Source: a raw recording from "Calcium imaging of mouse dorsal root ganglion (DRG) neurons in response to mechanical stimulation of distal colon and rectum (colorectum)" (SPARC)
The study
The authors remove the mouse colorectum with its spinal nerves and attached ganglia, keep them in warm Krebs solution, and record which DRG neurons respond to mechanical and chemical stimulation of the colorectum, and where they lie.

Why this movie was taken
It is one of many recordings, not chosen for what it shows and possibly uneventful. It films the L6 ganglion of mouse 20200101 (male, 13.5 weeks, saline group), live, widefield. VGLUT2 sensory neurons express the calcium sensor GCaMP6f (brighter when calcium rises); only a small share serve the colon. The stimulus, read from the file name, is probably graded distension (steps from 15 to 60 mmHg); onset times are not recorded. Top panel: fluorescence as deposited, reduced in size. Bottom panel: same field, aligned, each spot's rise over its baseline relative to its surroundings (black none, white 7%), lightly smoothed. It hides field-wide changes; focus shifts, movement or debris can light it up, and rings or crescents are probably dust on the optics. The 180 frames are one in 10 of 1800, so brief events can be missed. No time stamps (complete recordings of this series last about 30 to 35 s); scale not recorded.

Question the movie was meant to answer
Do any neurons in this ganglion change their calcium signal during the recording, and if so which, when and for how long?

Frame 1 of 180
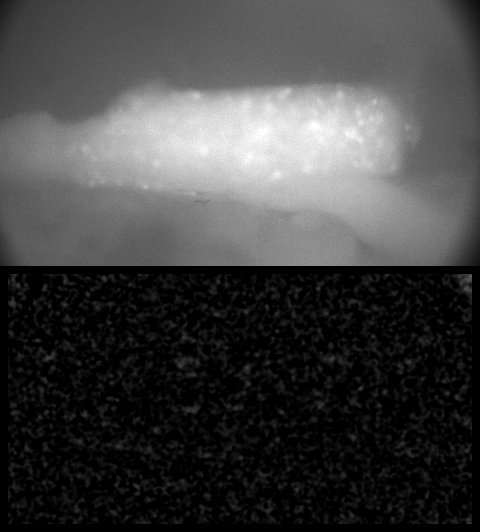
The L6 dorsal root ganglion holds the cell bodies of sensory neurons whose axons split, one branch running to the periphery and the other to the spinal cord. Here VGLUT2 neurons carry GCaMP6f, and their somata pack the elongated ganglion as bright spots over a diffuse glow, probably from out-of-focus neurons deeper in the tissue. The paler, spot-free tissue leaving one end and running beneath the other is probably nerve or root, where axons travel without somata.

When the colorectum is stretched, mechanically gated channels in afferent endings depolarise the axon. Spikes travel to the ganglion and can invade the soma, where voltage-gated calcium channels open and GCaMP6f brightens; calcium is then pumped out or buffered. In a very similar preparation GCaMP6f separated single spikes up to about 4 Hz, while faster firing merged into a raised plateau [PMC6513768], so the signal should fall within a few tenths of a second to about a second once firing stops. Graded distension should therefore pick out the few colonic afferents, with low-threshold cells joining at small pressures and high-threshold ones, probably including nociceptors, only at larger ones.

For now the ganglion appears to be at rest: the change map shows only fine speckle that does not follow the somata, and the faint patch at its corner lies outside the ganglion. The bright somata probably reflect sensor expression, depth and resting calcium, so brightness alone does not identify active neurons.

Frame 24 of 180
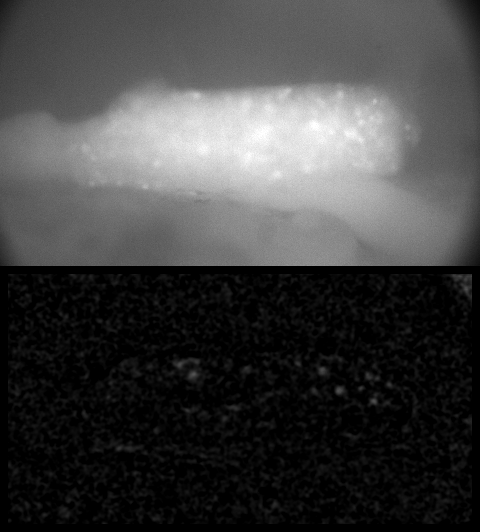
One neuron near the blunt end is probably admitting calcium while the ganglion lies still. A compact, soma-sized spot beside the bright cluster emerges at frames 4–5, is nearly 5% above its surroundings over frames 9–16, and eases to about 3% by frame 24. A rise over about a second and then a held, slowly sagging level would fit repeated spikes invading the soma and then slowing. Neither the focus nor the dust shadows shift measurably in this interval, so movement explains the rise poorly.

A neighbour nearer the ganglion's upper edge rises even earlier, by frames 2–3, to about 3%. In the end cluster one soma rises over the first few frames and weakens by frame 15, while the one beside it climbs by about frames 20–24. This staggered timing also argues against one common shift.

Another candidate lies at the opposite shoulder, where a compact spot climbs to about 2.5% by frames 7–16 and then begins to fade. The arcs next to it are probably optical, but the spot itself is soma-sized and changes with time as calcium would. Without a stimulus time, these cells could be low-threshold colonic afferents or spontaneously active.

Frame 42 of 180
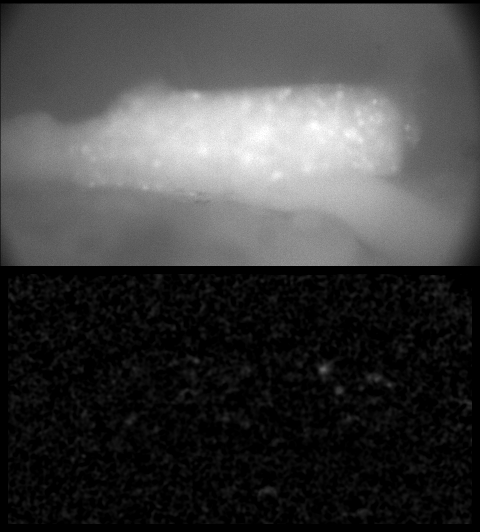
The two candidate neurons near the blunt end lose their calcium signal and then regain it, which probably means two separate bouts of firing. Both are still raised at frame 27, fall over about frames 28–31, and stay silent until about frame 38. The soma nearer the upper edge returns first, from frames 38–40, and is the stronger at frame 42; the one beside the bright cluster follows about two frames later, and points in the end cluster rise faintly too. If this is calcium, clearance emptied the somata in about half a second and a new burst of spikes then refilled them, perhaps because a distension step recruited these cells. The soma at the opposite shoulder decays much more slowly, reaching almost nothing by frame 39.

Movement is a rival, but a limited one. Dust crescents over mid-ganglion strengthen at frames 27–28, when the tissue makes a very small shift, and vanish over 37–39, when it shifts farther the other way. Focus barely changes, the fall trails the first shift by a frame or two, and the somata return at different moments after the second. These small shifts could mark colonic pressure being released and applied again, though that is a guess. Most of the ganglion shows no local rise.

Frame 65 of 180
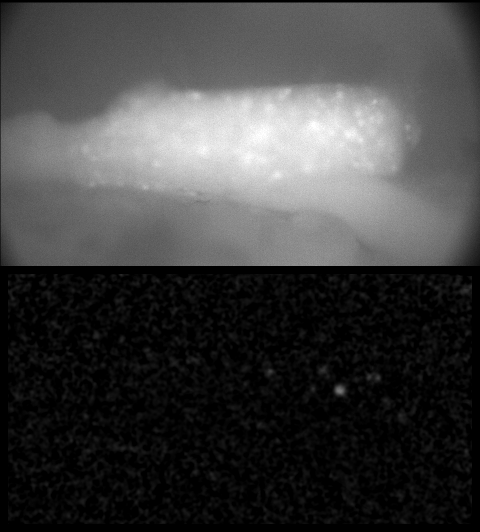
The neuron beside the bright cluster now behaves as a cell under sustained drive. Its signal strengthens by frame 46, dips slightly around frames 49–54, then climbs to its highest in this interval, about 4%, by frames 61–65. Throughout, the tissue stays in the slightly displaced position it took up near frames 37–41, easing back only a little, and focus is almost constant. The faint or missing crescents therefore mark this displaced position rather than a return to rest. A dip and climb while the tissue is held in place fit changing firing better than movement.

A rise lasting roughly 4 s outlives what GCaMP6f shows after a brief burst. The neuron is therefore probably still firing, with repeated spikes letting in calcium about as fast as pumps remove it. That would suit a slowly adapting stretch afferent during held distension, but the pressure trace is missing.

The neighbour nearer the upper edge behaves differently: it peaks around frames 41–45 and declines gradually to about half by frame 65, as an adapting afferent would. A pair in the end cluster stays weakly raised. The soma at the opposite shoulder gives a small second rise around frames 42–47 and fades. Most other somata show no local rise.

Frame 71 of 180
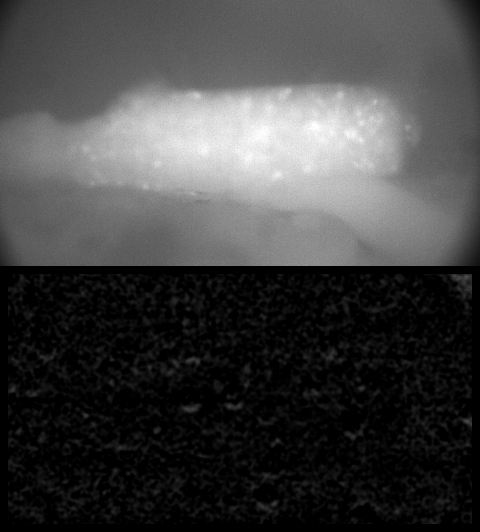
The neuron beside the bright cluster probably stops firing, or fires far less, and clears its calcium. Its signal stays strong through frame 67, weakens at 68 and 69, and is lost in the speckle by frame 71. A graded fall over roughly 0.7 s is what extrusion and buffering would give once few spikes reach the soma, and it ends a rise of about 5 s.

Movement weakens this reading. The dust crescents return abruptly at frame 66, so the tissue has shifted again, and a drift out of focus could also dim the soma. Yet the neuron keeps most of its signal for one or two frames after that shift, so displacement alone explains the delayed decay less well. A change in colonic pressure could both tug the ganglion and end the firing, but this is a guess.

The weak pair in the end cluster fades sooner, around frames 66–67, together with the shift, so it remains doubtful. No other soma shows a convincing new rise.

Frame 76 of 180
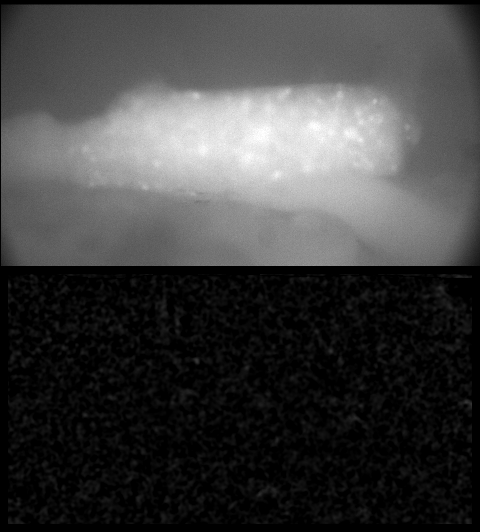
The ganglion is close to rest again, with no soma showing a convincing calcium rise. The neuron beside the bright cluster, which lost its signal by frame 71, stays at the level of the speckle through frame 76. The dust crescents fade at frame 75 and are gone by 76 as the tissue moves back to about the displaced position it held at frames 61–65, when this cell was bright, yet its signal does not return. That favours a real end to calcium entry, with pumps and buffers having cleared the soma, and it shows that the displaced position alone does not light this cell.

A small patch lies closer to the upper edge than the weaker neighbour did, about two soma widths away from it. It is there from about frame 68, strengthens slightly over frames 72–74 and weakens by 76. Its notched outline resembles the crescents and it changes when the tissue moves, so it is better read as optical than as a few spikes. The weaker neighbour itself is silent.

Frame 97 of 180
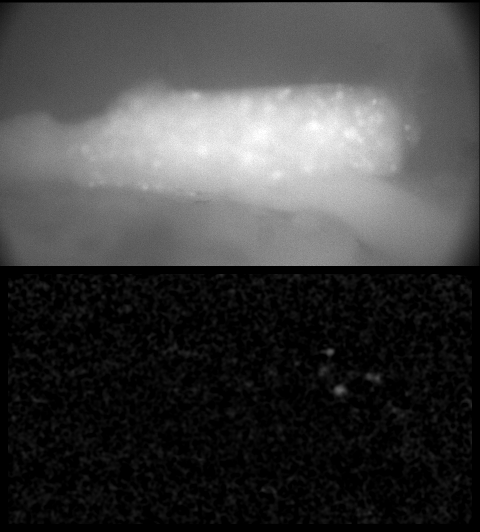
A small group of neurons near the blunt end probably starts firing again. The neuron beside the bright cluster is silent at frame 79, strong by 83 and still high at 97. A rise within about 0.7 s that then holds for over 2 s suggests repeated spikes keeping calcium entry balanced against clearance, as in its earlier long bouts.

Its neighbours differ in timing. A soma between it and the upper edge is raised by 78–79, peaks around 81–90 and weakens by 97, perhaps adapting. A spot closer to the edge is raised at 79, dims, then recovers by 97, and is the least secure because it flickers and lies at a margin. The pair in the end cluster begins as one spot at 79, is double by 87 and persists, so it is a reasonable candidate.

The tissue shifts at frames 75–76, before any of these somata respond: the upper soma follows by about two frames and the main one by four or five. It then holds its new position while the signals rise and change at their own rates, so displacement alone explains them poorly. The order, tissue shift first and then calcium, is what a renewed distension step would give, though no pressure trace confirms it. Most somata still show no local rise.

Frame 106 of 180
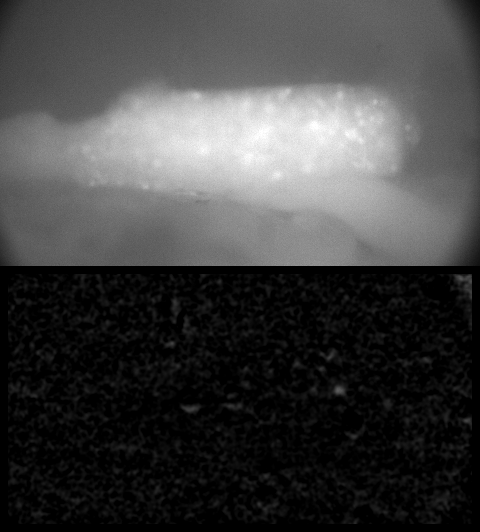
The neuron beside the bright cluster probably keeps firing while its neighbours fall quiet. Its signal is steady from frame 97 to 103 and only slightly weaker at 106, so this bout has now lasted about 4 s, similar to its two earlier ones. Calcium entry must still roughly match clearance, as repeated spiking in a slowly adapting afferent would allow. The dust crescents return at frame 105, yet this soma stays bright, so the shift alone does not explain its signal.

The neighbours are less secure. The soma toward the upper edge has faded gradually and is weak by about frame 105, which could be adaptation. The spot closer to the edge is almost gone by 99, rather abruptly for calcium clearance. The end-cluster pair weakens by 103 and is nearly lost by 105 as the tissue shifts, much as at frames 66–67, so I trust it less than I did at frame 97. A faint soma-sized spot flanking the main neuron around 101–105 is too brief and weak to count as a response.

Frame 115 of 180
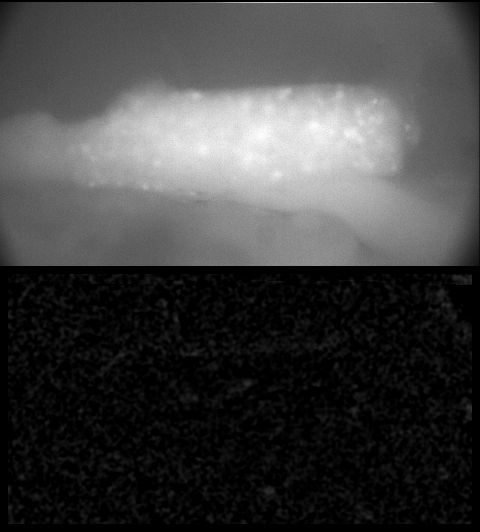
The neuron beside the bright cluster probably stops firing again and clears its calcium. Its signal is still clear at frame 107, faint at 109 and within the speckle by 111, a fall over roughly 0.7 s that ends a third bout of about 5 s. The dust crescents stay nearly constant while the cell fades and the other end-cluster somata keep their sharpness, so neither a fresh sideways shift nor a general defocus explains the loss. Pumps and buffers outpacing calcium entry fit better. No neighbour takes over: the faint mark toward the upper edge is crescent-like and does not behave like a soma.

As at frames 66–71, the decay follows a return of the crescents by a few frames. The cell has also gone quiet near frames 30, 71 and 111, about 7 s apart. This could reflect repeated pressure release or colonic contraction that both moves the ganglion and unloads the ending, but that is a guess. A larger shift is beginning at frame 115, so that frame's silence is weaker evidence.

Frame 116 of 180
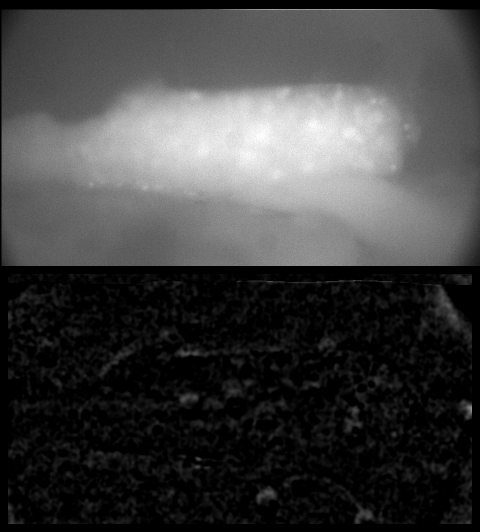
The ganglion is abruptly displaced, and probably tilted or moved in depth, between frames 115 and 116 (about 0.2 s), so this interval gives no reliable evidence of new firing. Somata in the end cluster that were sharp blur at 116 and leave dark holes in the change map. Their glow has spread as they left focus, which should not be read as a fall in calcium. At the same moment the ganglion's upper margin and the edge of the underlying nerve light up, along with patches outside the ganglion, where colonic afferent somata would not lie.

A diffuse, two-lobed patch appears at the end of the bright cluster. It does not lie over the neuron that fired in the earlier bouts but a few soma widths away, where the tissue is darker at rest, so light spilling from blurred neighbours would fill it in. The neuron's own position stays dark. The mid-ganglion patch and the round spot outside the ganglion lie where dust shadows sat before the shift, as tissue uncovered by a displaced shadow would. Colonic distension or contraction may have tugged the attached nerve, though this is a guess. The neuron could be firing again, but its signal cannot be read while it is blurred.

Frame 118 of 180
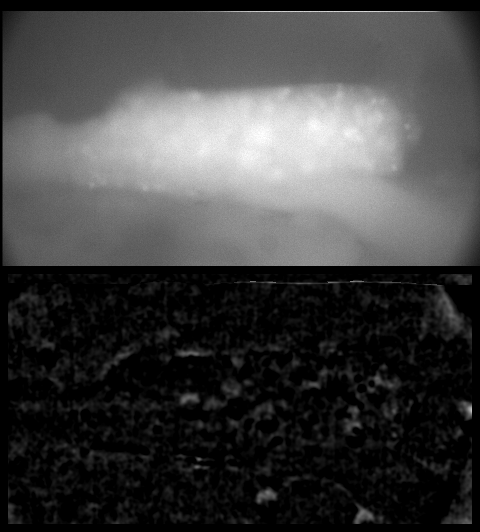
The ganglion keeps drifting out of focus, so the abrupt shift was the start of a movement that continues for at least another 0.3–0.4 s. Somata of the end cluster look softer by frame 118. Their dark holes in the change map grow from two to three, with faint halos alongside, as expected when each cell's light spreads over its neighbours rather than when its calcium falls.

The two-lobed patch by the bright cluster strengthens slightly, while the neuron that fired in the earlier bouts, a few soma widths away, stays dark in the change map. A widening dark area now borders the patch, and such bright-dark pairs fit displaced or defocused light better than calcium entry. A new bout could still be hidden, because blur spreads this neuron's light into its neighbours' glow. Other patches, along the margin and outside the ganglion, persist too, which again favours movement. No soma shows a convincing new response.

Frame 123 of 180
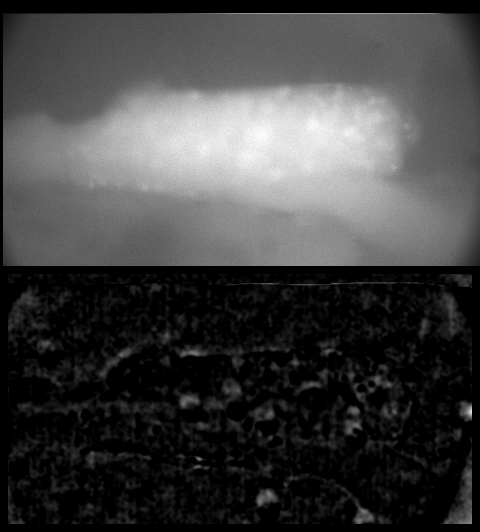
The ganglion has slowed from a rapid shift to a steady creep over about 0.9 s, and it is still moving slightly farther out of focus. The bright upper margin lengthens a little and dark areas widen in mid-ganglion, while the small holes left by blurred somata in the end cluster barely change. Some load may still be holding the tissue, such as a sustained distension pulling on the nerve, and slow creep is what soft tissue does under a held load, but this is a guess.

The two-lobed patch beside the bright cluster brightens gradually with the creep, as a dark gap would if blur kept carrying neighbouring light into it. The neuron that fired before lies a few soma widths away, and its own position stays dark. It began its earlier bouts near frames 4, 40 and 80, so another would be due about now, but blur would spread and dilute its signal. Its silence in the change map is therefore not evidence that it is quiet. No other soma shows a convincing response.

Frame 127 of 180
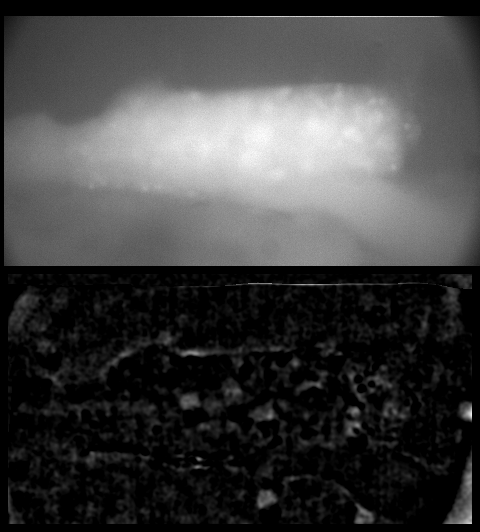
The ganglion still shows no separable calcium response over these roughly 0.7 s, and it is still moving. The image border shifts relative to the ganglion, so the tissue is drifting across the camera even though alignment holds it in place. The end-cluster somata look slightly softer by frame 127, and the dark holes they left persist. The pull on the tissue has probably not been released, though its source is unknown.

The two-lobed patch beside the bright cluster keeps its shape and strengthens a little, about 2 s after it appeared, in step with the growing blur. It lies away from the neuron that fired earlier, so it says little about that cell, whose position remains dark. A mid-ganglion patch broadens and brightens slightly by frames 125–127, but gradually and beside shifting dark areas, as defocused light would, so I would not count it as a newly recruited neuron.

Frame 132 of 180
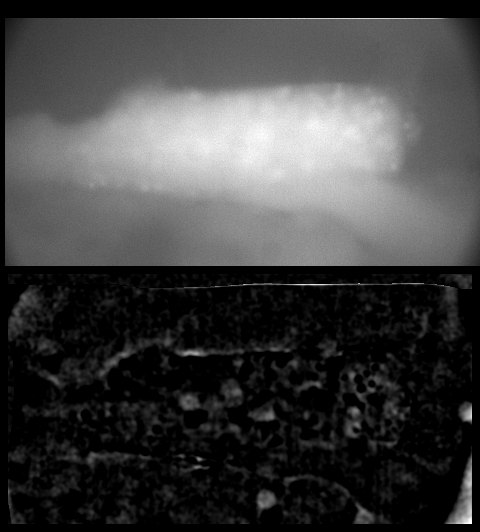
The ganglion is still being carried slowly out of focus, and no neuron shows a calcium rise that can be separated from that movement. Over these roughly 0.9 s the image border keeps sliding relative to the tissue, and the end-cluster somata soften further. The few dark holes there grow to about five by frame 132. These are somata with bright resting GCaMP6f whose light is spreading out, so the holes say little about their calcium. The ganglion's upper margin also lights up more continuously toward the nerve end, as an edge would if the tissue were still creeping.

The two-lobed patch beside the bright cluster holds its strength about 3 s after it appeared, as does the displaced margin. The neuron that fired earlier lies a few soma widths from it and shows only a trace of brightening at its own position from about frame 130, too weak to tell from blurred light. The mid-ganglion patches also stay beside dark areas without a transient-like rise or decay, which supports reading them as optical rather than as recruited neurons.

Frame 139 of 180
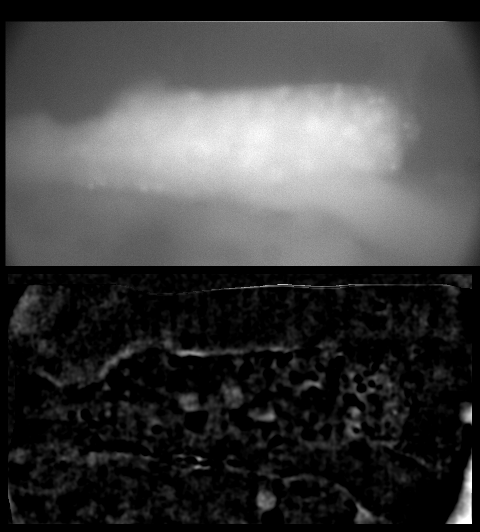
The ganglion goes on drifting slowly, and no soma shows a calcium rise that stands clear of that movement over these roughly 1.3 s. The image border keeps sliding past the tissue, the somata blur further, and the upper margin and dark holes left by end-cluster somata remain almost unchanged. Whatever is holding the tissue away from its starting position has probably not let go.

The two-lobed patch beside the bright cluster is now about 4 s old and keeps its strength. Its lower lobe curls around a small dark spot, as a bright soma's light would if it spread outward with defocus; calcium entry should instead brighten the soma itself. This supports an optical origin. The neuron that fired earlier is not under this patch. Its own position is very faintly raised compared with the start of the displacement, which could be diluted calcium signal or spilled light. Its earlier bouts ended after about 5 s, but only a return to focus could show whether it has been active. The mid-ganglion patches also hold steady, without the decay expected once firing stops.

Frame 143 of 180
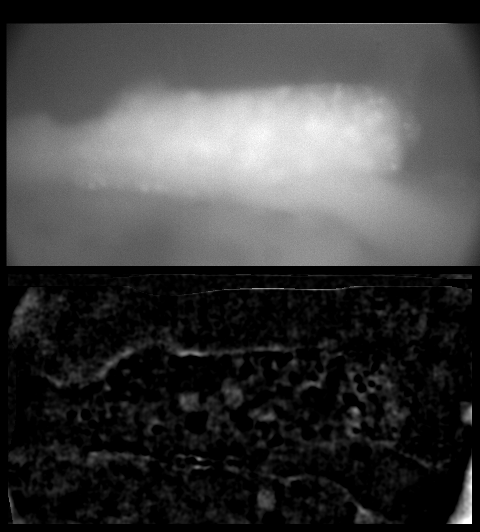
The ganglion is still displaced, and no neuron gives a separable sign of firing starting or ending. Over frames 139–143 the image border creeps a little farther, the end-cluster somata stay strongly blurred, and the two-lobed patch beside the bright cluster still curls around the same dark spot.

At frame 143 the patch, the upper margin and the mid-ganglion patches look weaker in the change map, but the fluorescence itself holds its level in that frame. The map is smoothed over time, so this dimming is not calcium being cleared and need not be a real change in the tissue.

The patch is now about 5 s old, when the earlier bouts ended, and has not faded. That again suits spilled or displaced light rather than a bout of firing. The neuron that fired earlier, a few soma widths away, stays only faintly raised, and whether it is active beneath the blur cannot be judged. No other soma shows a convincing rise.

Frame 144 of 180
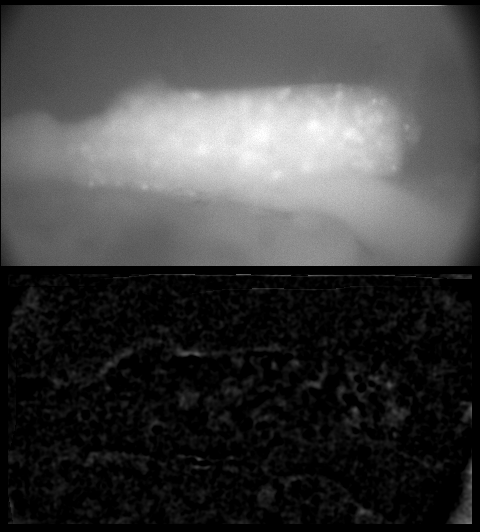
The ganglion springs back most of the way toward its earlier position and focus within one frame (about 0.2 s), so whatever held it away for about 5 s has probably let go. Blurred end-cluster somata become distinct again and the image border jumps back. This is refocusing, not calcium entry into many neurons at once. A fall in colonic pressure or the end of a contraction could release the attached nerve this abruptly, but that is a guess.

The two-lobed patch beside the bright cluster collapses to a faint remnant, together with the upper margin and the mid-ganglion patches. Calcium in a soma should take several frames to clear, as it did near frames 67–71 and 107–111, so that patch was displaced or defocused light. It was also not over the neuron that fired earlier, so its collapse says nothing against a bout in that cell. At that neuron's own position the signal goes the other way: it is slightly stronger now that focus is returning, as it would be if the soma still held calcium from a bout hidden by the blur. Glow and dark holes left in the map still surround it, so one frame cannot settle this.

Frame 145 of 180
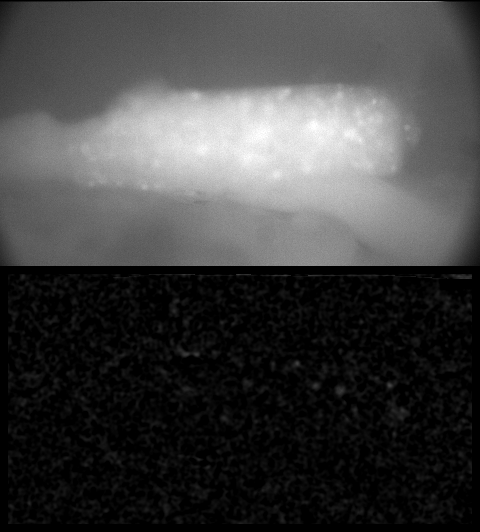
The ganglion completes most of its return over the next 0.2 s or so, and a few neurons near the blunt end are left with slightly raised calcium. The end-cluster somata are sharper, the image border has moved back further, and the dark holes and most of the glowing edges vanish from the change map. That supports my reading of them as defocused light.

What remains is weak but soma-sized: a spot at the position of the neuron that fired in the earlier bouts, about 2% above its surroundings, one flanking it, another nearer the upper edge and one in the end cluster. These cells could have been firing while they were blurred, and the main one is the best candidate because it has responded at this spot before. Bright somata returning to slightly different focus would look similar, and one frame cannot separate the two. Persistence or a graded decay would favour calcium. The broader patch farther into the end cluster is too diffuse to assign to one soma.

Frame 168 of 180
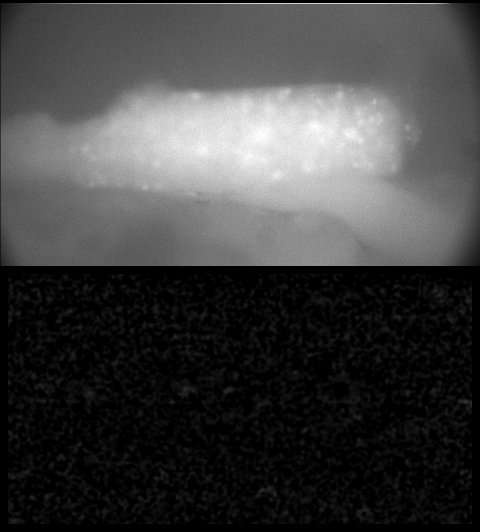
The neurons near the blunt end return to rest and stay there. The weak spot on the main neuron left at frame 145 falls stepwise, from about 2% to 1% by frame 148 and almost nothing by 150–151, and the others fade over a similar time. The end-cluster somata are already about as sharp at frame 146 as later, so this graded fall fits calcium clearance at the end of a fourth bout hidden by the displacement. It makes that bout probable, though its start and size cannot be known.

The main neuron then stays silent for over 3 s, longer than its earlier gaps of roughly 1.5–2 s, while the end-cluster somata remain sharp. Something that had been driving it repeatedly has probably stopped. Counting the hidden one, there were four active periods, the last with the largest tissue shift. Four rising distension steps would fit, and a closely similar preparation used four 5 s steps of 15–60 mmHg [PMC6513768], but without a pressure trace this is an inference.

A faint mid-ganglion patch toward the nerve end strengthens around frames 153–164 and fades by 168. It is slow and diffuse, and lies where crescents and defocus patches appeared earlier, so I would not assign it to a neuron.

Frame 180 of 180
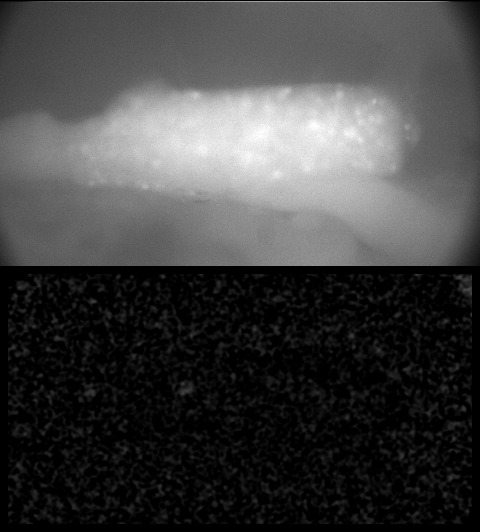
The neurons near the blunt end stay at rest to the end of the recording. The neuron beside the bright cluster has now been silent for over 5 s since about frame 150, and its neighbours show no lasting rise. Whatever drove the earlier bouts has probably ended, though without a pressure trace this cannot be tied to the distension.

One weak candidate appears where the ganglion tapers into the nerve: a compact spot, faint from about frame 158, reaches up to 2% by frames 170–173 and is still partly raised at 178. Spikes refilling one soma could do this, but so slow a rise is unlike the earlier bouts, the tissue still drifts slightly and other patches toward this end look optical, so I would not count it. The coarser speckle at frame 180 covers the whole field and is noise.

Overall, one neuron gives good evidence of three calcium rises of about 5 s (near frames 4–30, 40–71 and 80–111), and a graded decay after frame 145 makes a fourth, hidden by the displacement, probable. A neighbour toward the upper edge rose in the same three periods and declined within them. A soma at the opposite shoulder rose mainly in the first. The end-cluster responses remain uncertain.

